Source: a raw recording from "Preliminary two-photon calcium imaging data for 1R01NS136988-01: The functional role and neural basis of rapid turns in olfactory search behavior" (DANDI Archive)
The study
GLNO neurons relay self-motion information through the paired noduli of the fruit fly's central complex to the EPG compass neurons, which track heading. The authors image left and right GLNO neurons in tethered flying flies during mechanical or visual stimulation simulating rotation at different speeds, to ask how mechanosensation contributes to estimating self-rotation during rapid flight turns (saccades).

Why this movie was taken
It is one of many sessions, here with visual yaw motion, in a 3-day-old female Drosophila (sub-23; UAS-GCaMP7f;UAS-tdTomato x R76E11-Gal4). It was not chosen for what it shows and may be uneventful. Left panel: GCaMP7f, brighter with calcium. Right panel: tdTomato, an activity-independent reference, same field. The channels were identified from their dynamics because the file's labels appear swapped. The two noduli lie one above the other; which is the fly's left is not stated. Frames are about 0.38 s apart, each averaging 6 raw frames, for 59.69 s from the middle of a longer recording. Contrast is fixed separately for each panel; no motion or bleaching correction. Stimulus times, wing movements and scale are not given; the picture may be rotated or mirrored.

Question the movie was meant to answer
Does GLNO calcium in either nodulus change during a session of visual yaw motion in flight, and how do the two sides compare?

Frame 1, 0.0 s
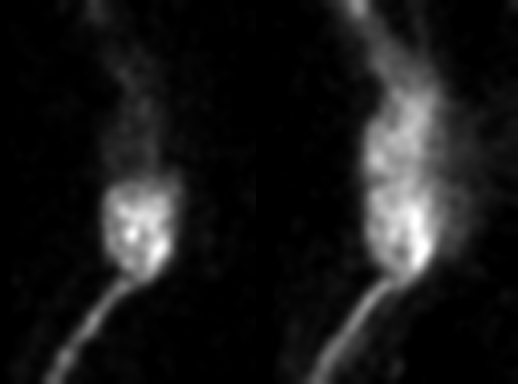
GLNO neurons carry self-motion signals from the lateral accessory lobe and gall into the noduli, paired midline neuropils of the central complex (PMC6283239). Connectome work places PEN neurons among their main targets there (PMC9477501); PENs shift the EPG heading bump around the compass, so a left-right difference in GLNO output could tell the compass which way, and how fast, the fly is turning. This session probes that input with visual yaw motion, reading calcium with GCaMP7f on both sides at once.

At the start the two sides are strongly unequal. GLNO terminals fill both noduli, as tdTomato shows, along with the neurite entering each one from opposite ends. Yet GCaMP7f is bright only in the lower nodulus and its neurite, more than four times the upper nodulus, which is barely above background. tdTomato looks somewhat stronger below too, but by no more than GCaMP7f light leaking into its channel would add, so cell quantity or focus cannot explain the gap. Calcium is therefore probably higher in the lower-side GLNO cells, in neurite as well as terminals, suggesting that the cells themselves are more active rather than a few boutons. One frame cannot tell a turn-related response from a standing asymmetry or unequal GCaMP7f expression; a later rise in the upper nodulus would help separate them.

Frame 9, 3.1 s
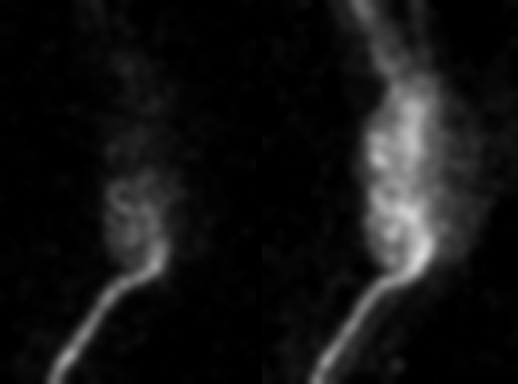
The lower-side GLNO neurons shut down most of their calcium signal. Their terminals brighten slightly at first and stay bright until about 1.9 s, then dim steeply, losing about two thirds of their GCaMP7f signal by 3.1 s. They remain about three times as bright as the upper nodulus, against roughly seven times before. tdTomato remains clear in both noduli, so lost focus cannot account for the loss, and the initial gap between the noduli was therefore largely activity, not a fixed expression difference. A fall within about a second fits a drop in firing followed by calcium clearance and GCaMP7f's own decay; the visual motion may have stopped or reversed, but withdrawn excitation and active inhibition look alike here.

The upper nodulus shows no reciprocal rise, so the sides have become more equal without trading places. The lower neurite behaves differently from its terminals: it brightens by more than half after the start, then loses only about a third of its signal while the terminals collapse. Slower calcium build-up and clearance in the axons could explain this, as could a high resting fluorescence there.

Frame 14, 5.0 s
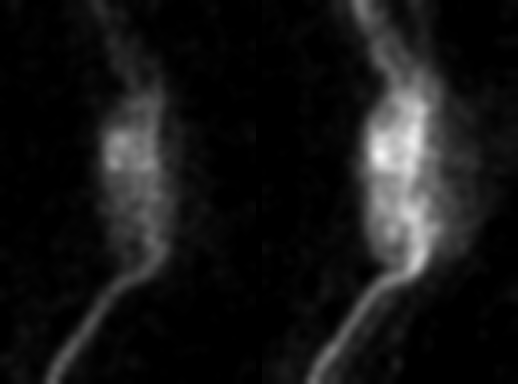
The two GLNO populations now trade places, as expected if each side prefers opposite yaw directions. At 3.4 s both noduli are similarly dim. The lower terminals then recover to a clear lead by 4.2 s, and by 4.6 s they have dimmed while the upper nodulus brightens enough to pass them, widening its lead by 5.0 s. Its GCaMP7f signal stops sharply at the border between the noduli, and its neurite also becomes visible as the lower one fades.

The upper cells therefore do express a working sensor: their signal has risen more than fourfold since 3.1 s, so their earlier dimness was low calcium. tdTomato shifts the same way but far less, in the pattern expected from GCaMP7f light leaking into its channel, so it does not cast doubt on the swap.

Opposed drive or mutual inhibition could produce this alternation, whether triggered by reversed visual motion or the fly's own attempted turn. The brief rise of both noduli at 3.8 s suggests the opposition is not strict. The patch beside the border is also strong in tdTomato, beyond what the leak adds, so it probably reflects denser terminals.

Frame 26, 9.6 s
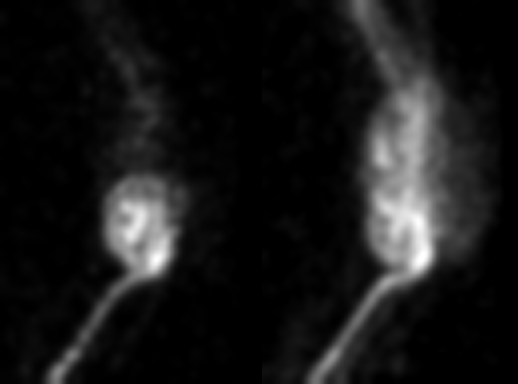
The GLNO populations reverse again, with the lower-side cells now strongly active and the upper side quiet. The upper terminals hold a modest lead, lapse at 6.5 s, recover by 7.3 s to about twice the lower signal and are fading by 8.8 s. Within the next 0.8 s, GCaMP7f surges throughout the lower nodulus and its neurite, while the upper nodulus falls below even its 6.5 s level. The opposite changes suggest a switch in turn-related drive, with suppression of the upper cells possible. At 6.5 s, however, the upper side's lapse did not raise the lower, so release from mutual inhibition is not enough; the lower cells probably need excitation of their own.

The lower neurite faded gradually until about 7.3 s, then brightened with its terminals, so its signal does follow activity and slower clearance explains its lag better than fixed fluorescence. The upper patch weakens in tdTomato as its GCaMP7f falls, but only by about what the leak of GCaMP7f light accounts for, so dense terminals remain the best reading of the patch.

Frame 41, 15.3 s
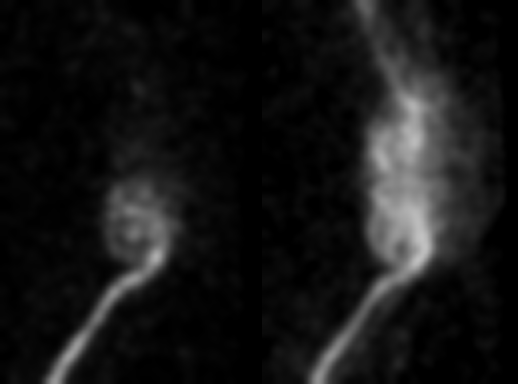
The lower-side GLNO neurons hold their calcium high for between five and six seconds, then abruptly lose about half of it. Their terminals stay bright through 14.9 s except for a partial dip, deepest at 11.1 s, that recovers by 12.2 s; then GCaMP7f falls steeply by 15.3 s. This resembles the first shutdown and suggests drive that is sustained but not constant, then withdrawn or inhibited. tdTomato also weakens in the lower nodulus, but that is the loss of GCaMP7f light leaking into its channel rather than a tissue shift.

The upper side stays quiet and fades further, rising at neither the dip nor the collapse. Silencing the lower cells therefore does not promptly release the upper ones, again suggesting that each side needs its own excitation.

The lower neurite brightens gradually during the active period and at 15.3 s still exceeds its 9.6 s level, although its terminals are far dimmer. This supports slow calcium build-up and clearance in the axons, making the terminals the better readout of rapid changes.

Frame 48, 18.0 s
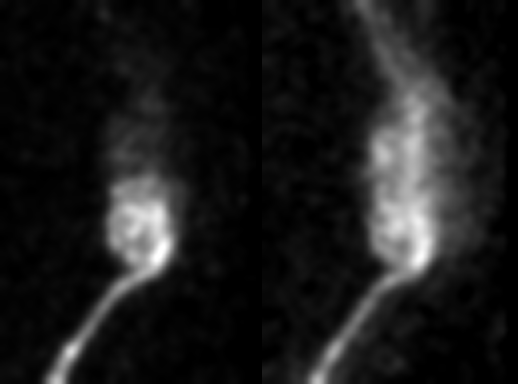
The GLNO populations briefly exchange the lead, then the lower-side cells return to strong activity. The lower terminals stay at their reduced level through 16.1 s while the upper ones begin to rise. By 16.5 s the lower signal has dropped to match the upper, and at 16.8 s a dim ring of upper terminals leads. The lower terminals rebound by 17.2 s and keep brightening through 18.0 s, while the upper ones sink back. A short turn or reversal of visual motion, or its brief pause, could produce this.

The upper rise starts before the lower cells make their final drop and then overlaps it, more than a second after the larger collapse at 15.3 s. Separate excitation of the upper cells therefore fits at least as well as release from inhibition. The lower neurite dims by 16.8 s and recovers within 0.4 s, so its build-up can be quick even though its clearance is slow. tdTomato shows both noduli throughout and weakly mirrors the swap through leaking GCaMP7f light, which cannot inflate the GCaMP7f change itself.

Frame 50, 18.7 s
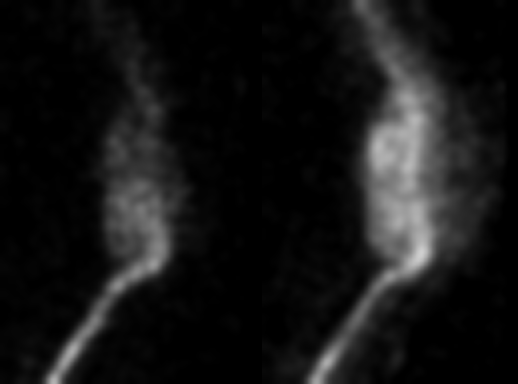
The lower-side GLNO neurons end this active bout after about a second and a half. Their terminals begin to dim by 18.4 s and lose most of their GCaMP7f gain by 18.7 s, so the burst is far shorter than the earlier one of more than five seconds. Such unequal bouts could follow a variable visual stimulus or the fly's own turning attempts; without stimulus times, these remain guesses.

The upper terminals brighten slightly and their neurite becomes faintly visible, but they stay below the lower side. The populations are converging, with at most the start of an exchange. tdTomato evens out between the noduli mainly because less GCaMP7f light now leaks in from the lower side, so it gives no reason to doubt the lower loss.

Calcium falls in the lower terminals and in the axon bundle curving along the nodulus, while the neurite outside dims little. This again fits faster calcium clearance near the terminals, or a higher resting signal in the neurite.

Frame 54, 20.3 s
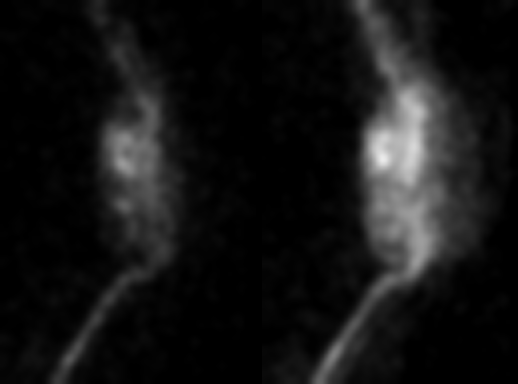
The exchange that was only starting now completes: the upper-side GLNO neurons take over and hold the lead for more than a second. The lower terminals dim further by 19.1 s as the upper ones brighten past them, and from 19.5 s GCaMP7f is clearly stronger in the upper nodulus. The fall and rise overlap, which fits opposed turn-related drive or quick release from inhibition, whether visual motion or the fly's own turning sets it.

The lower neurite follows its terminals down, dimming mostly by 19.5 s, so its earlier persistence was largely delayed clearance rather than a high resting signal. The upper neurite likewise brightens after its terminals, becoming clearer by 19.9 s and 20.3 s.

The upper patch is bright again in both GCaMP7f and tdTomato. The tdTomato gain is about what leaking GCaMP7f light adds, so it follows from the calcium rise instead of undermining it. Both the upper gain and the lower loss are therefore mostly calcium.

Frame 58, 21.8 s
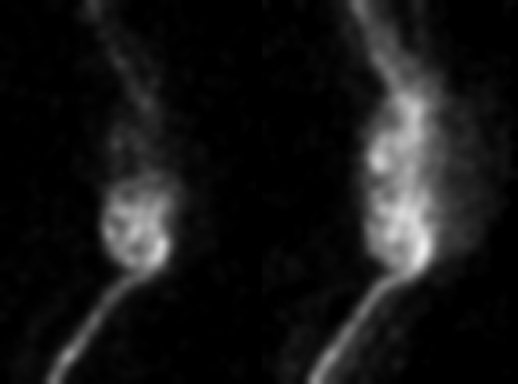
The upper-side GLNO neurons lose their lead gradually, then the lower-side cells switch on abruptly. The upper terminals still form a clear GCaMP7f ring at 20.7 s, fade through 21.0 s and are about as dim as the lower ones by 21.4 s. Only then does the lower nodulus surge, within a single 0.4 s step, as the upper one falls further.

The early upper fade precedes any strong lower rise, so lower-cell activity is unlikely to have started it; waning drive is more plausible. The later drop could include inhibition linked to the lower surge, or simply continued calcium clearance. Visual motion slowing and then reversing would fit this sequence, as would a new turn attempt by the fly.

The lower neurite brightens with its terminals, consistent with whole-cell excitation. tdTomato also tilts toward the lower side, but keeps the upper nodulus clearly visible while its GCaMP7f nearly vanishes, so tissue shift or bleed-through cannot easily explain the reversal.

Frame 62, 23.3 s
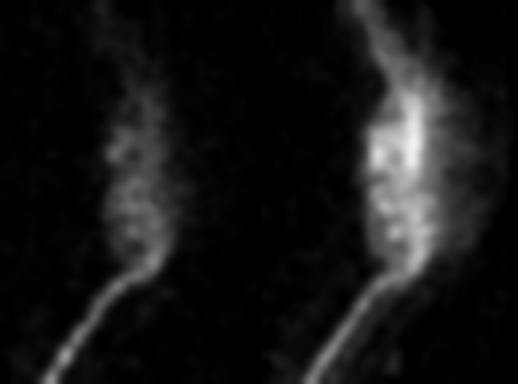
The lower-side GLNO neurons complete another short bout, lasting roughly a second and a half like the one that ended at 18.7 s. GCaMP7f keeps building in their terminals and incoming axon bundle to a peak at 22.6 s, eases by 23.0 s, then drops steeply by 23.3 s. Continued excitation followed by its withdrawal or active inhibition fits. The similar length may reflect a repeated stimulus or turn attempt, but two bouts cannot establish a rhythm.

The upper terminals are faintest around the lower peak and begin to return as the lower cells fade, leaving the sides close to matched. This could be new drive or release from inhibition. tdTomato also brightens along the upper nodulus. About half of that is GCaMP7f light leaking in as the upper calcium rises; the rest, near a tenth of the signal, could be a small tissue movement, far less than the 70% GCaMP7f rise there. The lower loss is larger still, and again leaves the neurite brighter than most terminals.

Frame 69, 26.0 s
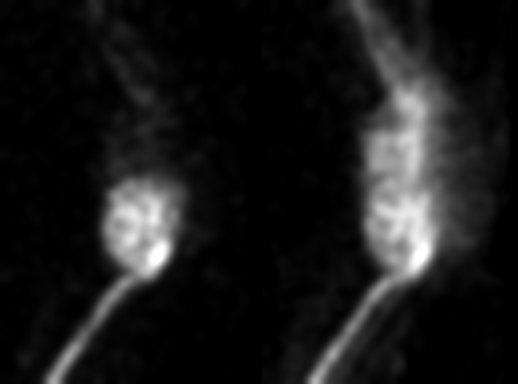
The GLNO populations repeat the previous exchange: the upper-side cells lead modestly for about a second, both sides go quiet, then the lower-side cells switch on strongly. Upper terminals lead from 23.7 s to 24.5 s while the lower ones dim further. By 25.3 s GCaMP7f is low in both noduli, yet tdTomato stays strong in the upper one, so the upper fade is a real calcium loss. The upper cells thus quieten before the lower terminals begin to rise at 25.6 s and surge at 26.0 s, which again argues for waning drive rather than inhibition from active lower cells. The further upper drop during the surge could still include inhibition.

The lower terminals brighten at 25.6 s while their neurite is still dim, supporting the terminals as the faster readout. The very bright spot where axons enter is also strong in tdTomato, even allowing for leaking GCaMP7f light, so dense axons probably contribute.

Lower-side surges now fall near 17.2, 21.8 and 26.0 s. This near-regular spacing hints at a repeating visual stimulus, but three events are few.

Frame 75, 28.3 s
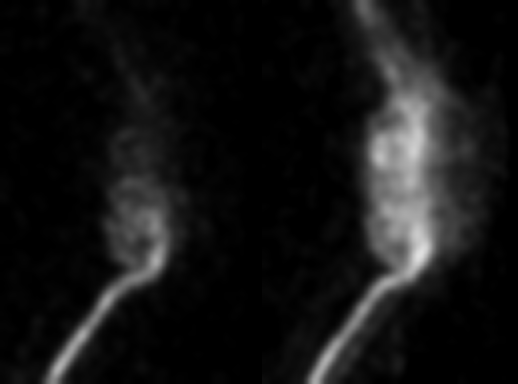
The lower-side GLNO neurons complete another bout, this one lasting about two seconds. GCaMP7f in their terminals peaks at 26.4 s, eases slightly but stays strong through 27.5 s, then falls steeply across 27.9 and 28.3 s, as expected if sustained turn-related drive is withdrawn or opposed. The upper terminals stay quiet throughout, with only a faint outline at 28.3 s and no real rise. tdTomato holds steady in the upper nodulus and falls only in the lower one, where less GCaMP7f light now leaks in, so nothing suggests that tissue movement shapes the loss.

Falls near 18.7, 23.3 and 28 s are now about as evenly spaced as the onsets, strengthening the case for a repeating stimulus, though a rhythm in the fly's own turning remains possible.

The lower neurite is still brightening at 26.4 s and outshines most terminals at 28.3 s, so it lags at both onset and offset. Slower calcium exchange in the larger-calibre axon bundle probably explains this. The entry spot noted at 26.0 s proves continuous with that bundle, supporting dense axons as its source.

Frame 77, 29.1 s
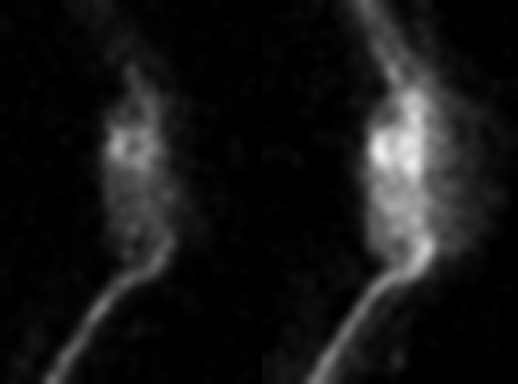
The upper-side GLNO neurons take over again as the lower bout finishes draining. By 28.7 s both noduli are similarly dim, the upper terminals having risen while the lower ones fell. At 29.1 s GCaMP7f brightens sharply in the upper nodulus beside the border, and its neurite begins to show. The near-simultaneous fall and rise fit reversed turn-related drive or quick release from inhibition, and cannot separate them.

The new ring lies over the strong tdTomato patch. That patch brightens too, but only by the GCaMP7f light that leaks into its channel; allowing for this, tdTomato hardly changes while GCaMP7f in the upper nodulus rises more than threefold from 28.3 s. The ring is therefore a calcium rise in terminals that are dense there.

The lower neurite dims progressively, trailing its terminals again. Upper leads now begin near 19.1, 23.7 and 29.1 s, less evenly than the lower falls, so a strictly periodic stimulus remains unproven.

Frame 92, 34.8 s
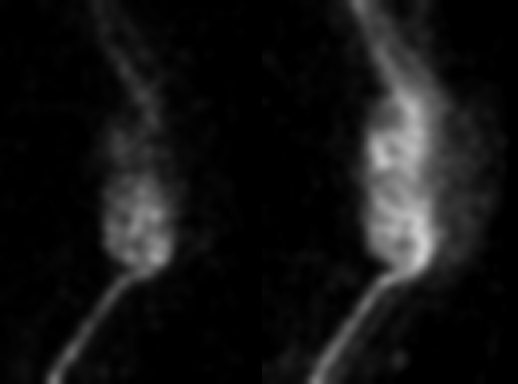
The upper-side GLNO neurons keep the lead for about five seconds, with one lapse, before the lower-side cells return. GCaMP7f holds in the upper terminals at 29.8 s, is fading by 31.0 s and falls until both noduli are equally dim at 31.4 to 31.8 s, then rebuilds within 0.8 s to its strongest level yet of this lead. The upper patch in tdTomato dips and recovers too, mostly through leaking GCaMP7f light; any tissue movement is small beside the nearly threefold GCaMP7f change. As at 6.5 s, the upper lapse brings no lower rise, so the lower cells again seem to need their own excitation.

That excitation probably arrives between 34.1 and 34.8 s. The upper terminals have begun to fade by 34.1 s, when the lower ones are at their dimmest; the lower terminals and neurite then brighten to about half the level of a full bout as the upper ones collapse. This surge comes more than 8 s after the last, roughly double the earlier spacing, so a regular cycle could survive only if one response was skipped. The lower neurite kept dimming past 32.1 s, making a missed strong bout unlikely.

At 34.8 s the upper neurite outlasts its terminals, so slow axonal clearance probably applies on both sides.

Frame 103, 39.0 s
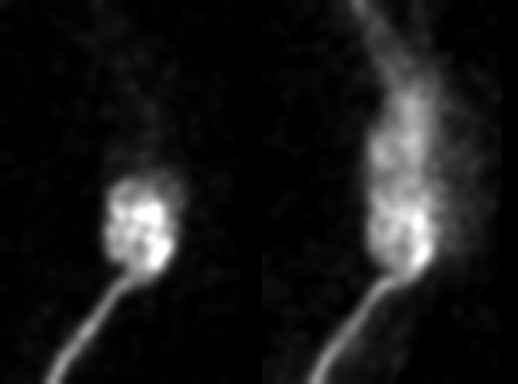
The lower-side GLNO neurons fail to sustain the activity seen at 34.8 s, flicker weakly, then switch on strongly. GCaMP7f in their terminals drops by 35.6 s to nearly the faint upper level, partly recovers at 36.3 s, and fades again by 37.5 to 37.9 s. After a slight rise at 38.3 s, the terminals surge at 38.6 s, with the neurite following by 39.0 s, to about twice the 34.8 s level. Response size is therefore graded, perhaps by visual speed or the strength of the fly's turn attempt.

The upper terminals never take the lead, and their neurite fades even though tdTomato still shows the upper nodulus well. Quiet lower cells thus again do not automatically release the upper side. tdTomato tilts toward the lower nodulus at 39.0 s by about the GCaMP7f light that leaks into it, so the surge is calcium rather than tissue shift.

Lower onsets near 17.2, 21.8, 26.0, 34.8 and 39.0 s could fit a roughly 4.3 s cycle with one missed response, though this remains a guess; the weak rise at 36.3 s does not fit it.

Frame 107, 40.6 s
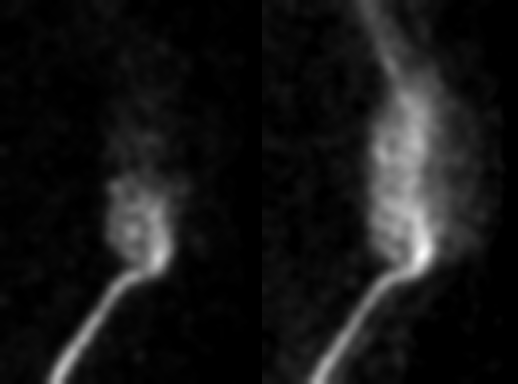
The lower-side GLNO neurons lose much of the activity that began at 38.6 s, but do not fall silent, in a bout that peaks at its onset. GCaMP7f is strongest across their terminals at 39.0 s, eases slightly through 40.2 s, then falls steeply by 40.6 s to about half its peak, still at least twice the level of the quiet periods. The early easing could be adaptation or declining turn-related drive, and the late drop a partial withdrawal or inhibition. tdTomato's tilt toward the lower nodulus relaxes as less GCaMP7f light leaks into its channel, which does not exaggerate the decline.

The upper terminals hardly brighten by 40.6 s, so there is no exchange.

The lower neurite keeps brightening until about 40.2 s while its terminals fade, then, with the entering axon bundle, outshines most of them. This repeats the axonal lag at onset and offset, and fits slower calcium handling there.

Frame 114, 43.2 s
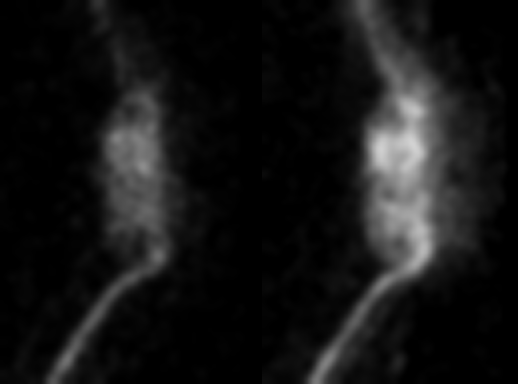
The lower-side GLNO neurons rally, then hand the lead gradually to the upper-side cells. Their terminals partly recover to a second, smaller peak at 41.3 s, so the 40.6 s fall was a dip within a longer, waning bout. GCaMP7f drops again by 42.1 s and rises a third, weaker time at 42.5 s. The upper terminals meanwhile brighten steadily, approaching the lower ones at 42.9 s and leading modestly at 43.2 s. This slow crossover fits turn-related drive shifting sides over about a second, although release from inhibition remains possible.

tdTomato also tilts toward the active side, as expected from GCaMP7f light leaking into its channel. The upper patch was already clear in tdTomato at 42.1 s while GCaMP7f there was faint, so the exchange is mostly calcium.

The upper neurite becomes visible, while the lower one dims but still outshines its terminals, as slower axonal clearance predicts. A 4.3 s cycle would put a lower surge near 43 s; the upper lead instead weakens that guess.

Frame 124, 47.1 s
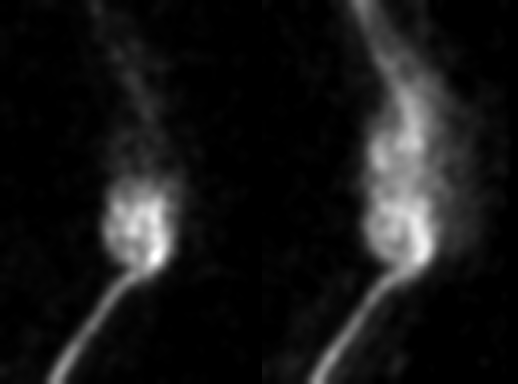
The upper-side GLNO neurons hold a modest lead for about three seconds, then lose it abruptly as the lower-side cells switch on strongly. Upper terminals dip at 44.0 to 44.4 s while tdTomato there stays bright, so this lapse is probably a real calcium loss. They recover by 45.2 s and begin fading by 46.3 s. Between then and 47.1 s, GCaMP7f surges across the lower nodulus and the upper terminals nearly vanish, as expected if turn-related drive reverses. tdTomato tilts the same way, but far less.

The lower neurite fades steadily until it is barely visible at 46.3 s, although tdTomato still outlines it, then brightens with its terminals. Its resting signal is therefore low, and its lag reflects slow clearance. The upper neurite again outlasts its terminals.

This surge comes about 8 s after the 39.0 s onset, like the earlier long gap, and both gaps contain a prolonged upper lead. Fixed-interval stimuli of varying direction could explain that, reviving a rhythm only as a guess.

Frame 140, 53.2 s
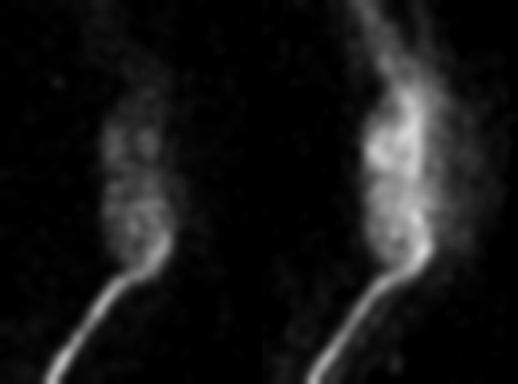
The lower-side GLNO neurons sustain their activity for about six seconds, matching the long bout that ended near 15.3 s, then shut down. GCaMP7f in their terminals dips briefly at 47.4 s, just after the surge, stays high, dips again at 50.1 s and climbs to its strongest level by 51.3 to 52.0 s, before much of it is lost by 53.2 s. Peaking late argues against simple adaptation, which I suggested for the bout at 39.0 s, and favours drive that is renewed and then withdrawn or opposed. Two successive stimuli or turn attempts in one direction could produce this, though that is a guess.

The upper terminals stay quiet, with their neurite fading slowly, until a faint ring returns as the lower side collapses. It doubles the upper signal but still leaves it below the lower one. tdTomato in the upper nodulus barely changes between 52.8 and 53.2 s, so this return is calcium rather than tissue shift.

The lower neurite brightens through 52.0 s and outshines its terminals at 53.2 s, again fitting slow axonal calcium build-up and clearance.

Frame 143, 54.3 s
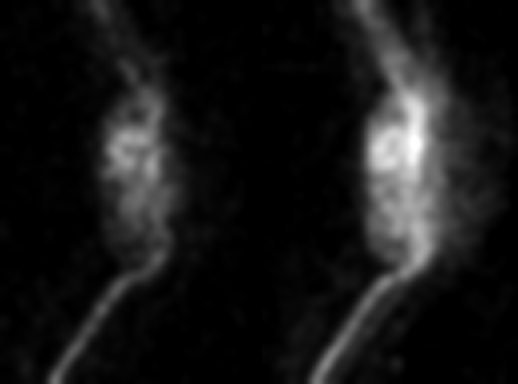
The upper-side GLNO neurons take over as the long lower-side bout finishes draining, completing another exchange. GCaMP7f in their terminals rises clearly by 53.6 s, already leading, and keeps building into a ring by 54.3 s, while the lower terminals fade. The overlap fits turn-related drive that reverses, or release from inhibition. After the other long bout, the upper cells took over a second to gain the lead; here they need about 0.4 s after the collapse. That variable delay argues against a fixed rebound and favours separate excitation, though one comparison is weak.

tdTomato in the upper nodulus brightens only by about the GCaMP7f light that leaks into it, both at 53.6 s and as the ring forms, so the whole rise is mostly calcium.

The lower neurite dims steadily and the upper one becomes visible, each following its terminals. The lower nodulus's remaining signal is strongest near the border, perhaps through blur from the active upper terminals.

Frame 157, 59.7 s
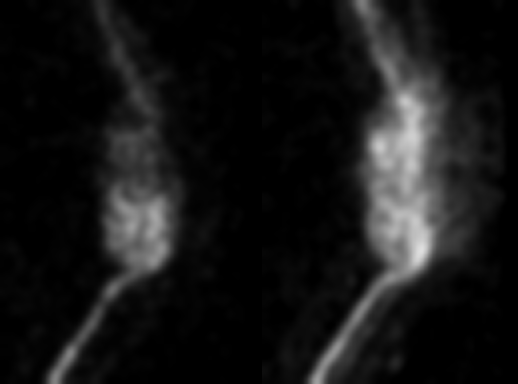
The upper-side GLNO neurons keep the lead for about five seconds, nearly as long as the longest lower-side bouts, then the lower-side cells take it back. GCaMP7f in the upper terminals is fading by 56.2 s and lowest at 56.6 s, rebuilds to a second peak at 57.8 s and wanes by 58.9 s, as renewed turn-related drive would produce. The lower terminals stay low during both fades, so they again seem to need their own excitation. It arrives between 58.9 and 59.7 s: GCaMP7f more than doubles across the lower nodulus while the upper drops further.

tdTomato follows the upper peaks weakly and tilts lower at the end, as leaking GCaMP7f light predicts, and still shows the upper nodulus clearly, so the reversal is mostly calcium. The lower neurite fades until about 58 s, then brightens with its terminals; the upper neurite again outlasts its own.

This surge comes about 12.6 s after the last, roughly three 4.2 s intervals, which modestly supports fixed-interval stimuli of varying direction. Over the session, then, both sides change, mostly in opposition. The lower side makes the larger GCaMP7f swings in absolute brightness, but relative to its own quiet level each side rises about four- to fivefold.

